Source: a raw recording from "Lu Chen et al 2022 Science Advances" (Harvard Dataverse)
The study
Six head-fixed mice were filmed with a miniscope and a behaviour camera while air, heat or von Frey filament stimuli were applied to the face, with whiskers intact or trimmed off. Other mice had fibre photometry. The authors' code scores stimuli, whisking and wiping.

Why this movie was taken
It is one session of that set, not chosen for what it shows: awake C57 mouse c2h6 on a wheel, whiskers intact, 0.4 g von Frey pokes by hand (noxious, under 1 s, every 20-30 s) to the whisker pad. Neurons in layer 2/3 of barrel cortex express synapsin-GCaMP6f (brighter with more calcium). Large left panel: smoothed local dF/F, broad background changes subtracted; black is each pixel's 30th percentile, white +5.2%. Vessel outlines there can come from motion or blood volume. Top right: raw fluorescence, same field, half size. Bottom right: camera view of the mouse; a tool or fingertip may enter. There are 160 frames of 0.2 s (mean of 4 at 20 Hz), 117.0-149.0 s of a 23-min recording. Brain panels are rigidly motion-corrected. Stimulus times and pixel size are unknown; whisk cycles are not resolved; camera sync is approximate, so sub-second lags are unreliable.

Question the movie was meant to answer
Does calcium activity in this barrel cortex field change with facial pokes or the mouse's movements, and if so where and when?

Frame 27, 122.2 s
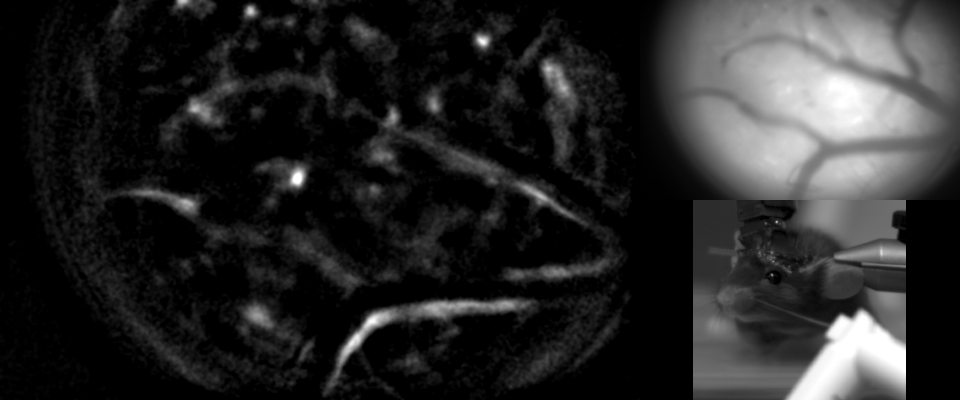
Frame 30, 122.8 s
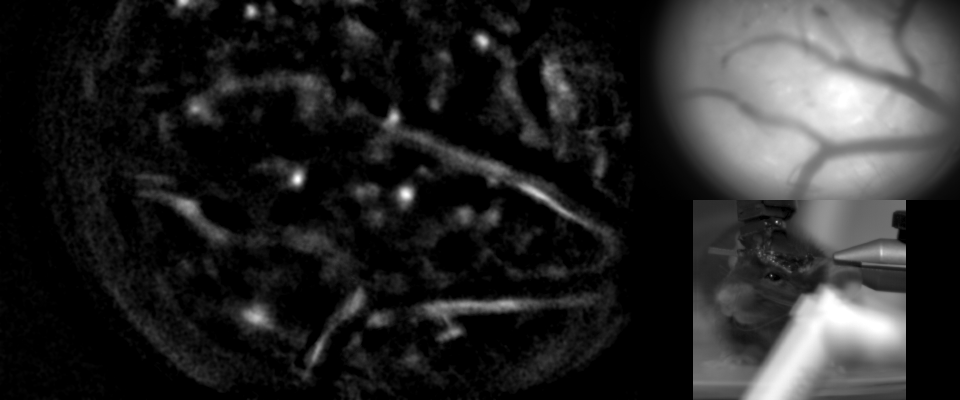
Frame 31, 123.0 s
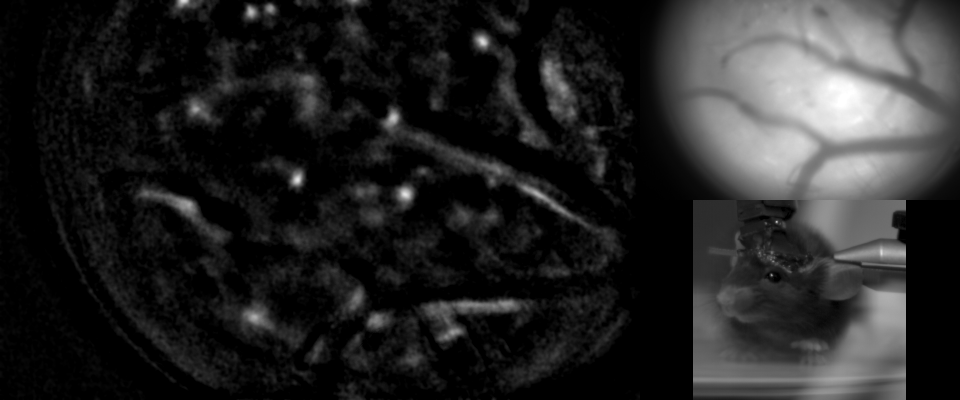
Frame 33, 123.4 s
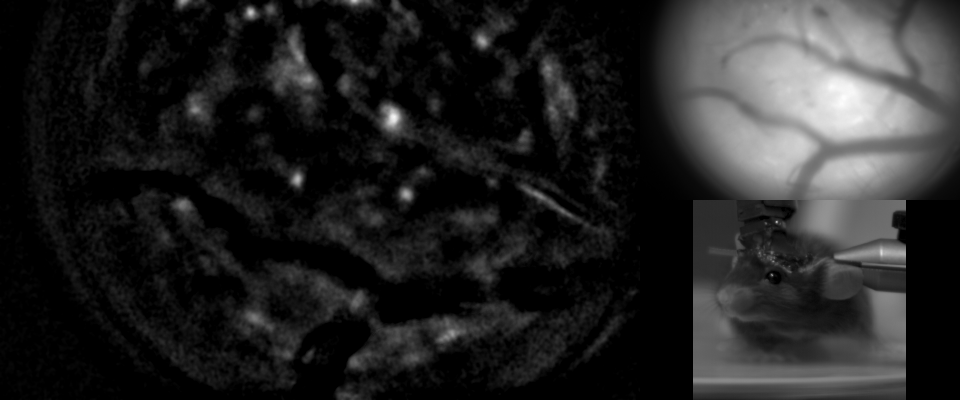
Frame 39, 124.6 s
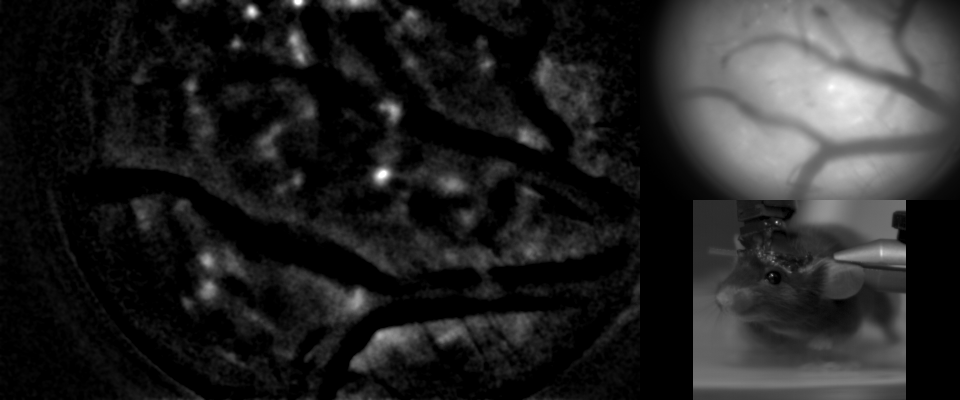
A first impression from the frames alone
Two approaches of the same filament drive different tissue domains, both before visible bending. Seen: raw fluorescence rises from 121.6 s, mainly near the trunks (about 8%). At the second approach it rises from about 140 s, below the lower vessel's thin end (about 11%). Both rises start 1-1.5 s before the filament bends or the mouse squints firmly, and extra force adds little to the first. Known: barrel cortex is somatotopic by whisker. Inference: the response labelled as noxious may largely map which whiskers the shaft brushes, so averaging pokes by nominal stimulus time would blur domains and misplace onset.

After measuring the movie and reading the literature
Cortex patches brighten before the bristle bends
In one mouse, two approaches of the same bristle each brightened a different patch of whisker cortex about one to one and a half seconds before the bristle visibly bent, possibly because it touched different whiskers, hairs or skin on the way in, which the film cannot show.

The cause is untested: contacts with whiskers cannot be seen, no single-whisker map exists here, and the film holds only two approaches. What is seen is narrower and solid for this film.

In 2 of 2 approaches a different part of the field brightens first. On the first, tissue below the lower vessel and its branch leads at about 121.4-122.0 s, then the area between the trunks and the upper right. On the second, lower-left tissue leads at about 140.3 s, and an upper-centre patch follows. The two leading domains barely overlap (IoU 0.014). Each approach beats every equally long tool-free window in the film, and the domains survive removal of image shift, defocus and whole-field brightness. Display scaling, 0.2 s averaging and one-photon blur affect size, timing and borders, but would not move the response from one place to another.

Both rises come before visible buckling, by 1.0-1.2 s and 1.4 s, and bending adds nothing to either leading domain. But on the second approach the mouse narrows its eye just as the lower-left domain rises, so that rise does not precede the facial reaction.

A simple cause is that the filament touches different hairs on its way in. It first lies under the eye and at the back of the whisker pad; later it starts on the lower cheek and climbs onto the pad. Across films, a pre-bend localised rise exceeds chance in 3 of 7 intact approaches, from 2 of 4 mice, and in 0 of 4 trimmed ones. That direction fits whisker touch, but the difference is not significant (p = 0.21).

Several results count against it. Trimmed c2h6 shows weak changes before or around bending. The second c2h5 approach and all three in c2h1 and c2h2 are unremarkable, though high ongoing activity makes the last two insensitive. Late in the second approach the filament nearly reaches its first position while the maps are anticorrelated. c2h5 starts to move as its domain rises. The clock was checked usefully only in two other movies, with brain lagging by 0-0.4 s. Early skin force and self-movement remain live rivals.

The principle is known: layer 2/3 columns prefer a principal whisker, and a 2022 study removed all whiskers and fine hairs before von Frey stimulation so that skin contact could be detected. The source paper could not be retrieved. This is a caution about timing hand-held pokes in this mouse's session, a new case of a known kind.

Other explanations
1. Skin contact force or light nociception before visible buckling (20%). For: force rises before buckling; the second rise coincides with a squint; weak pre-bend changes in trimmed c2h6. Against: the eye stays open until f29 in the first approach, and no trimmed approach (0 of 4) exceeds null. Trimming and skin contact are not cleanly separable here.
2. Active reaction (whisking, squinting, flinching, running) (15%). For: B starts with eye narrowing and slightly more motion at f116-118; c2h5 starts moving at about f18-20. Against: no squint or clear motion change at f23-25 in the first approach. Whisking is unresolved.
3. Camera clock error placing bending too late (about 5%). Against: lag 0-0.4 s in two other movies; unverified in this one.
4. Spontaneous activity by chance (under 5%). Against: both approaches beat every tool-free window and the top 18 steps fall near approaches. For: only two approaches; c2h1 and c2h2 show equally strong activity without the tool.
5. Motion, defocus, blood or processing artefact (under 3%). Against: the rises survive regression, are broad and positive, and come from the raw panel, not the background-subtracted one. Later vessel darkening (f36-39) probably is blood volume and motion.

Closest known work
Nearest: PMC9243138 (opened). Same: von Frey on the whisker pad with mouse barrel cortex recorded; onset was found by 200 Hz camera after removing ALL whiskers and tiny hairs to detect application to the skin, so the contact problem is already handled there. Differs: 10 g filament, electrophysiology, layer 5b maximum when the filament bends, no approach-path comparison. LEFT AS NEW: only that in one intact mouse two approaches had separate leading layer 2/3 domains 1-1.4 s before visible bending.
PMC1914403 (opened): layer 2/3 columns driven best by a principal whisker, with diffuse neuropil calcium signals. Differs: anaesthetised, controlled deflection, two-photon.
PMC4764557 (abstract only): barrel cortex recorded while whiskers track walls in running mice; no von Frey.
PMC6565743 (abstract only): layer 2/3 activity rises with running and whisking without touch; supports rival 2.

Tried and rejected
Motion, defocus and global gain as the cause: regressed out, domains remain. Chance: null windows. Clock offset: camera-to-brain motion cross-correlation, informative only in c2h5 and c2h1. 'Both rises precede the squint': rejected for the second approach. A fixed map from filament position to domain: not supported late in the second approach. A general effect across mice: c2h1 and c2h2 did not exceed null; there the filament comes from in front of the snout and ongoing activity is high (95th percentile 8.6-11.3%), so the test is insensitive. In trimmed c2h2 bending was hidden, so its windows are approximate. Arrival and bending frames were read by eye, unblinded, from 0.2 s frames. c2h2's second intact approach was seen but not scored.

